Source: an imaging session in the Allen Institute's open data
# Arrival, presence and departure: how layer 2/3 of visual cortex handles a familiar picture

When a well-known picture flashed in front of this mouse, excitatory cells in its primary visual cortex answered in sequence. Some fired briefly as the picture arrived. Others kept firing while it stayed. A third set fired when it vanished. The responses followed different rules. Cells that signalled the picture's presence were boosted by a change of picture and by running, and they weakened over the hour. Cells that signalled its departure gained nothing on average from a change or from running, and did not reliably weaken.

The other surprise was the eye. Its slow sideways drift altered about half of the responses, in some cases tenfold, so that one picture was carried by partly different cells from minute to minute. That drift hid part of the effect of running and imitated part of the effects of arousal and habituation.

## The circuit and the experiment

Layer 2/3 of primary visual cortex receives much of its visual drive from layer 4, combines it with local and feedback input, and passes the result to higher visual areas. Its excitatory cells fire rarely and selectively. Inhibitory cells, including those that make somatostatin or the peptide VIP, help set how strongly they respond. The inhibitory cells were not visible here.

The Allen Institute imaged 260 usable excitatory cells in one plane, 175 µm deep, at 31 frames per second. The cells made the calcium indicator GCaMP6f, which brightens when they fire. The mouse, a 118-day-old male, had been trained to lick when a picture changed and had seen the same eight natural pictures in 15 earlier sessions. This was its first passive session with them: the spout was withdrawn and nothing could be earned.

For an hour, a picture appeared for 250 ms every 750 ms, with grey in between. Each picture repeated about 12 times before another replaced it. There were 355 changes and 191 omitted flashes. After five minutes of grey screen, a 30-second film played ten times. The mouse was head-fixed on a disc. It ran during 15% of the flashes and rested during 82%.

All measurements below come from this one session. Mechanisms are interpretations, since nothing was manipulated. Ranges in brackets are 95% confidence intervals.

## 1. Cells mark the arrival, presence and departure of a picture

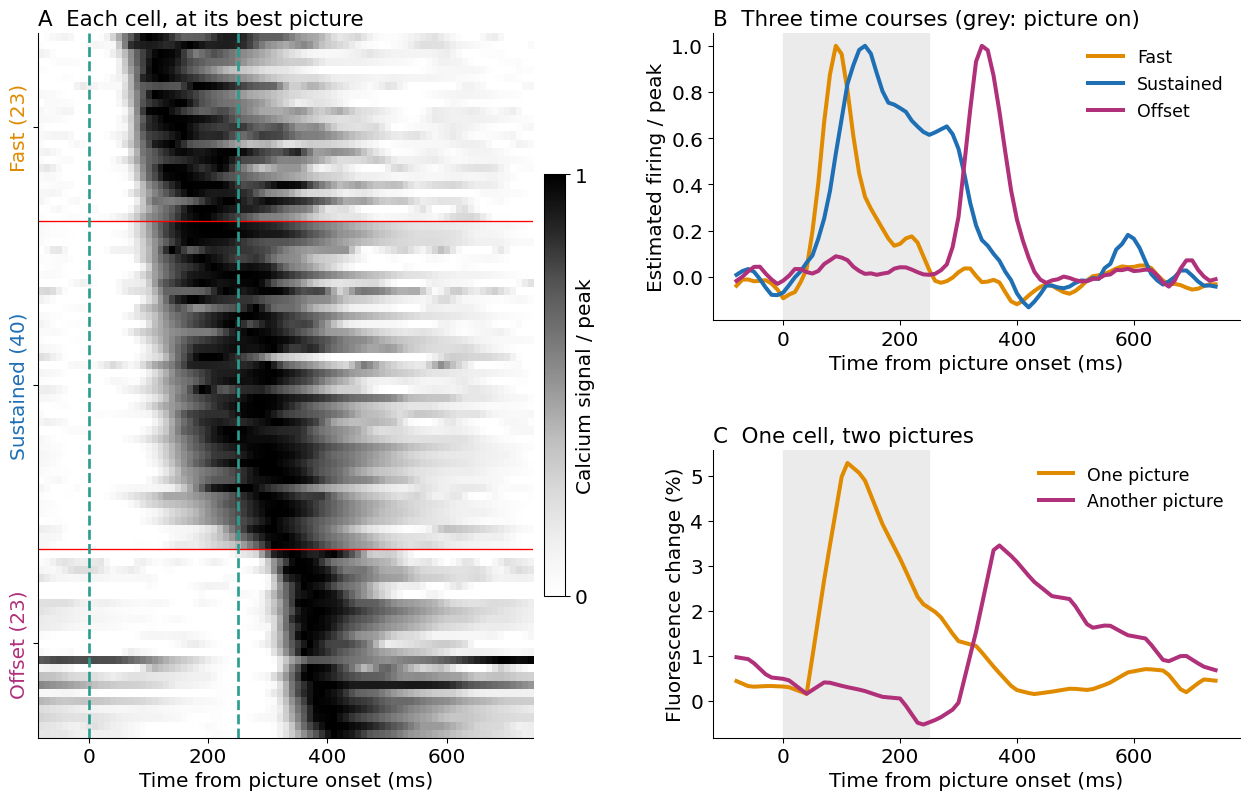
*A: responsive cells in order of timing; dashed lines mark the picture's start and end. B: group averages with the indicator's slow decay removed. C: a cell that signals the arrival of one picture and the departure of another.*

Eighty cells (31%) responded dependably, with an average rise of at least 1% in fluorescence to one or more pictures. None did so when flash times were scrambled. Including fainter responses raised the share to 52%. Of the 80 cells, 52 answered just one of the eight pictures. Cells preferring the same picture lay no closer together than other cells.

Twenty-three **fast cells** reached half their peak within 100 ms of picture onset, typically at 79 ms, and then quickly stopped firing. Forty **sustained cells** got there later, typically at 138 ms, and as a group kept firing until about 50 ms after the picture ended. These two groups are parts of a continuum. Each cell nevertheless kept its place in the order, with a correlation of 0.86 between separate halves of the trials.

Twenty-three **offset cells** reached half their peak 77 ms after the picture disappeared, almost exactly the delay of fast cells after its arrival. They were not echoing the glow of the surrounding mesh of axons and dendrites, the neuropil, whose rise at that moment was about twenty times smaller. Omitted flashes drew almost nothing from them, so they needed a real picture to vanish. Offset responses have been noted before in this task (Garrett et al., 2020, eLife).

Six cells belonged to both an onset group and the offset group, and five of those were fast cells. Their clear arrival and departure responses were to different pictures, though with so few cells that could be chance. It would fit a simple mechanism. For a cell that detects local changes in brightness, removing a picture resembles presenting its negative. Fast and offset cells may therefore be one kind of transient detector, meeting patterns of opposite contrast. Sustained cells may depend more on slower, recurrent excitation. Their receptive fields were not mapped, so both ideas are guesses.

## 2. Eight well-chosen cells identify most flashes

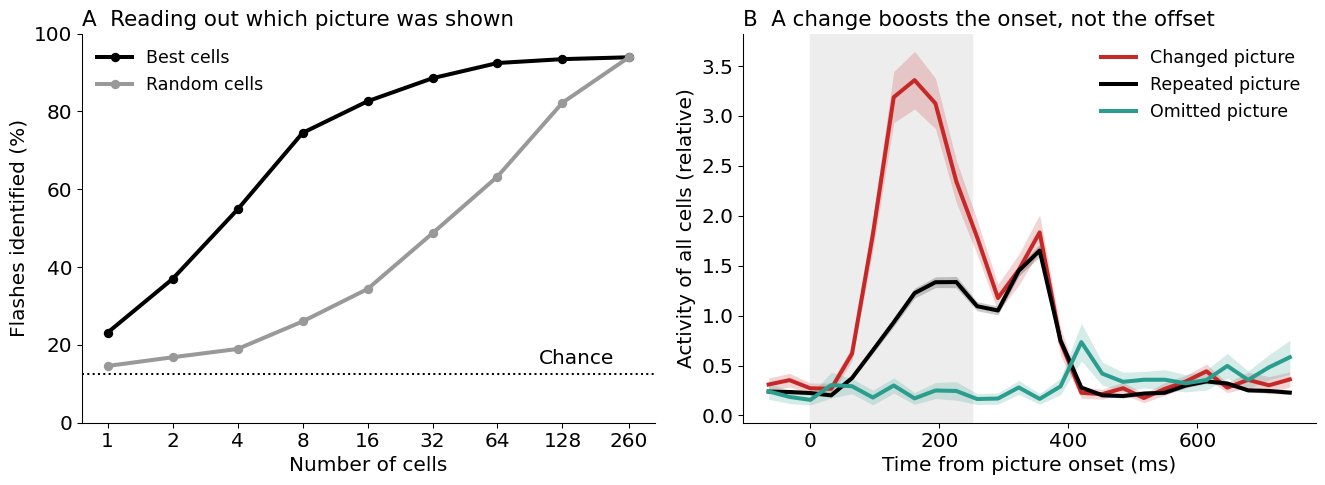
*A: identification of single flashes, on trials not used to choose or weight the cells. B: population activity around changed, repeated and omitted flashes; grey marks the picture period. The blip near 420 ms in the omitted trace comes mostly from a handful of trials.*

On an average flash, only four or five of the 260 cells produced a distinct calcium event, the sharp jump that marks a burst of firing. Over the hour, 29 cells supplied half of all such activity. Even so, a weighted sum of the cells' signals identified the picture on 94% of single flashes, against 12.5% by chance. It reached 90% on the first flash of a new picture, when no glow from earlier repeats could help.

The information was unevenly spread. The best eight cells, one per picture, reached about 75%, and the best 32 reached 89%. Eight random cells managed 26%, and it took 128 random cells to reach 82%. A downstream neuron would gain greatly from choosing its inputs. The strong responders held no monopoly, however. The 180 remaining cells together reached 52%, and the neuropil alone reached 85%.

A new picture could be identified on 42% of flashes by 100 ms and on 81% by 160 ms. Just after the picture ended, the 23 offset cells alone identified it on 48%. The layer thus names a picture again as it leaves, less accurately and largely with different cells. This is the expected product of narrow tuning: when a cell fires for only one picture, its rare activity is very informative.

## 3. A change boosts the arrival but not the departure

Although a change no longer earned anything, it evoked 2.2 times (2.0–2.5) as much event activity during the picture as a repeat did. Events emphasise large bursts, and in plain fluorescence the factor was 1.6. At rest the event boost was still 1.8-fold, so running does not explain it. At their preferred pictures, sustained cells gained 42% in fluorescence; the 29% gain of fast cells was too variable to be certain. The boost was gone by the second flash.

It did not even survive to the end of the first. Population activity after the changed picture vanished was 1.0 times (0.85–1.17) the usual amount, and offset cells responded, if anything, slightly less. Changes were also much harder to read out than identity. The population ranked a change above a repeat only 69% of the time, where chance is 50%.

Omissions produced no comparable burst. Only one cell showed a clear slow rise. Late in the gap, population activity crept up to 1.6 times its usual between-flash level, still well below a picture response. This matches the published rarity of omission responses in excitatory cells, about 2%, whereas many VIP cells ramp up during omissions (Garrett et al., 2020).

The likeliest mechanism is adaptation of the inputs specific to each picture, nearly complete after one flash. A changed picture would arrive through rested synapses. A general surprise signal might have been expected to lift the offset response too, unless it is very brief. Why offset responses do not shrink with repetition is unknown.

## 4. Eye position shifts which cells carry the picture

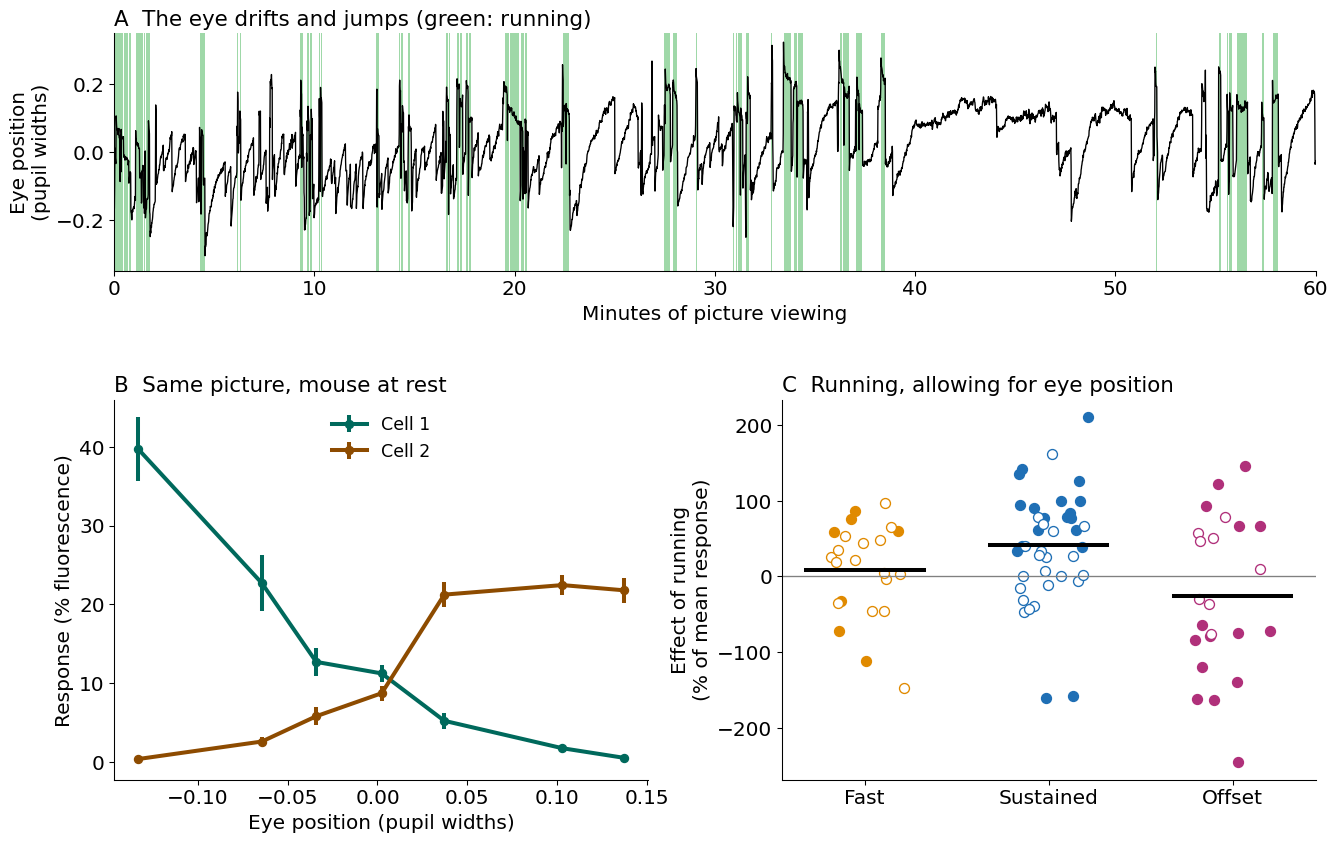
*A: horizontal eye position. B: two strongly affected sustained cells that prefer the same picture. C: the effect of running on each response; filled points are individually significant and bars are means.*

At rest the eye drifted slowly in one direction, often for tens of seconds, and then jumped back. Its usual range was only about three-tenths of the pupil's width. That was enough to rearrange the population.

About half of the responses in the three groups depended on horizontal eye position in the resting mouse. This held after allowing for pupil size, elapsed time and movement of the brain. They included 20 of the 26 strongest responses. Where it mattered, eye position typically explained an extra 7% of flash-to-flash variance, and up to 61%. About four-fifths of the affected responses differed at least twofold between the two outer thirds of the eye's range.

Cells disagreed about the best position, with roughly equal numbers favouring each side. The two cells in the figure, among the most extreme, preferred the same picture and traded places. One fell from a 40% response to under 1% as the eye crossed its range, while the other rose from under 1% to 22%. A shared change in arousal would hardly do that.

Nor was this a coincidence between two slow trends. On 71 occasions the eye jumped while one picture kept repeating. Within a few flashes, responses shifted in the direction predicted from the cells' behaviour at other times (correlation 0.41).

The probable cause is geometric. Each cell views a small part of the scene, and an eye movement slides different edges into it. An internal signal of eye position cannot be excluded. Either way, 15 sessions of experience had not made these cells indifferent to where the eye pointed. Part of what looks like their unreliability is systematic.

## 5. Running favours sustained cells

Running is known to raise visual responses in this layer, through changes in inhibition whose details are disputed (Pakan et al., 2016, eLife). At first sight, the sustained cells here were evenly split: running significantly strengthened 12 and weakened 11.

But running also shifted the eye, by a tenth of a pupil width on average. With eye position allowed for, 17 sustained cells were strengthened and only two were weakened. The group's average gain was 41% (17–64%) of its mean response. Most of the apparent suppression could be attributed to the eye having moved off the cell's preferred view.

The other groups did not share this gain. Among fast cells, four were strengthened and three weakened. Among offset cells, five were strengthened and ten weakened, with no reliable average change.

Within rest, fast and offset responses were both about a third smaller when the pupil was wide, a sign of arousal, than when it was narrow. But a wide pupil also went with a different eye position. Allowing for that and for elapsed time, fast responses still fell by 35% (14–56%) of their mean size. Offset and sustained responses fell by only about 10%, neither reliably.

Picture identification barely benefited from running, at about 95% against 94% at rest. The cells did reveal the behaviour itself. The whole population ranked a running flash above a resting one 91% of the time, and 32 random cells did so 74% of the time. Some of that signal may reflect the eye or tissue movement.

One plausible account is that running supports the recurrent excitation that prolongs a response. Low arousal, in contrast, might favour a brief burst from the thalamus as the picture arrives. The pupil was 28% wider during running, so locomotion and high arousal cannot be fully separated here.

## 6. Sustained responses fade, even to long-familiar pictures

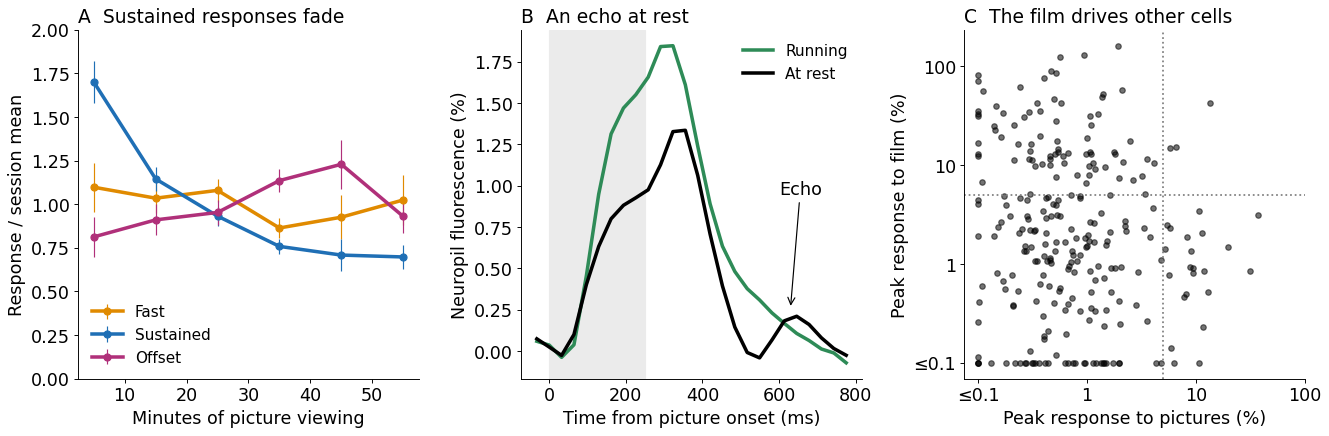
*A: responses across the hour, before allowing for eye position. B: average neuropil signal; grey marks the picture. C: each cell's peak response to pictures and film; dotted lines mark 5%.*

In the last quarter of an hour, sustained cells gave only 48% (37–64%) of their response in the first quarter. Fast cells kept 92% and offset cells 118%, neither a reliable change. Most of the loss came early. In the nine clearest sustained cells, the typical decay time was about 11 minutes.

Part of this was again the eye, whose average position shifted over the hour. Allowing for eye position, pupil and running left late responses at 65% (52–82%) of early ones, with 16 sustained cells declining significantly and two growing. The strictest comparison, between resting flashes matched for eye position and pupil, left 78% (61–99%). The unexplained loss is therefore about a fifth to a third.

Bleaching or loss of focus is an unlikely cause. Resting brightness fell by about 5% in all three groups alike, and it did not predict which sustained cells faded. The division between groups was not sharp, however. Allowing for eye position, pupil and running left offset responses at 86% (65–113%), not clearly different from sustained ones. Some fast cells faded too, and exact latency predicted the decline weakly at best. Picture identification at rest slipped only from 96% to 93%.

Familiar stimuli are known to recruit somatostatin inhibition in visual cortex, at least in layer 4 across days (Hayden et al., 2021, Journal of Neuroscience). Growing inhibition that arrives too late to stop the first spikes would trim sustained responses and spare transient ones. That is a guess. One session cannot separate habituation from the mouse discovering that the pictures no longer pay.

## 7. The resting cortex echoes each flash

At rest, the neuropil signal peaked about 340 ms after picture onset, fell to a trough near 530 ms, and rose again near 640 ms. The screen had by then been grey for almost 400 ms. This echo was about a fifth the size of the main response. It followed all eight pictures and appeared in every quarter of the session. During running, the signal decayed smoothly with no echo.

Cell bodies took part, their event activity rising 2.4-fold from trough to echo. Only four cells showed it convincingly on their own, so it was mostly a thinly shared network event. The brain showed no matching sideways movement. The echo was also absent at the end of an omitted flash's interval, when the next picture was equally due. It is therefore better explained as an after-effect than as anticipation.

The 300 ms between peak and echo corresponds to a rhythm of a little over 3 Hz. Fluctuations at 3–4 Hz that were not locked to the flashes were nearly ten times more powerful during rest with a narrow pupil than during running.

Electrical recordings have described visually evoked 3–5 Hz oscillations that reduce cortical responsiveness (Einstein et al., 2017, Journal of Neuroscience). Familiar stimuli can also induce oscillations near 5 Hz (Gao et al., 2021, Journal of Neuroscience). The echo is probably one cycle of a related rhythm, perhaps a rebound from inhibition in the loop between thalamus and cortex. Calcium signals cannot establish its source.

## 8. A film recruits many cells that the pictures left quiet

The film evoked 3.1 times the rate of event activity seen in the hour of pictures, and 2.4 times when only rest was compared, even at matched pupil size. Much of this reflects its lack of grey gaps: against the picture periods alone, the resting ratio was 1.4.

Many of the quiet cells proved capable of strong responses. By a stricter standard, a repeatable peak above 5%, the film drove 83 cells, where about seven would pass by chance. The pictures drove 25. Only three cells met the standard for both, where two unrelated sets would share about eight. Sixty of the 83 film cells had shown no dependable picture response even by the ordinary standard. The film thus drove a third of the quiet cells, about the same share as it drove among the picture-responsive ones.

Selectivity is the simplest explanation. A film offers motion and hundreds of frames, and so matches many more cells than eight still pictures can. An average six-second stretch of it drove about 26 cells, much like the eight pictures. Familiarity may also have thinned the picture responses, as it does in other mice trained on this task (Garrett et al., 2020), but this comparison cannot show that. Cells were found by their activity, so wholly silent ones are missing from every count.

In this patch of cortex, then, being a strong responder was mostly not a fixed property of a cell. It depended on the scene, on where the eye had drifted, on the animal's state, and on whether the picture was arriving or leaving. The active cells changed with all of these, while the identity of the picture remained readable on more than nine flashes in ten.

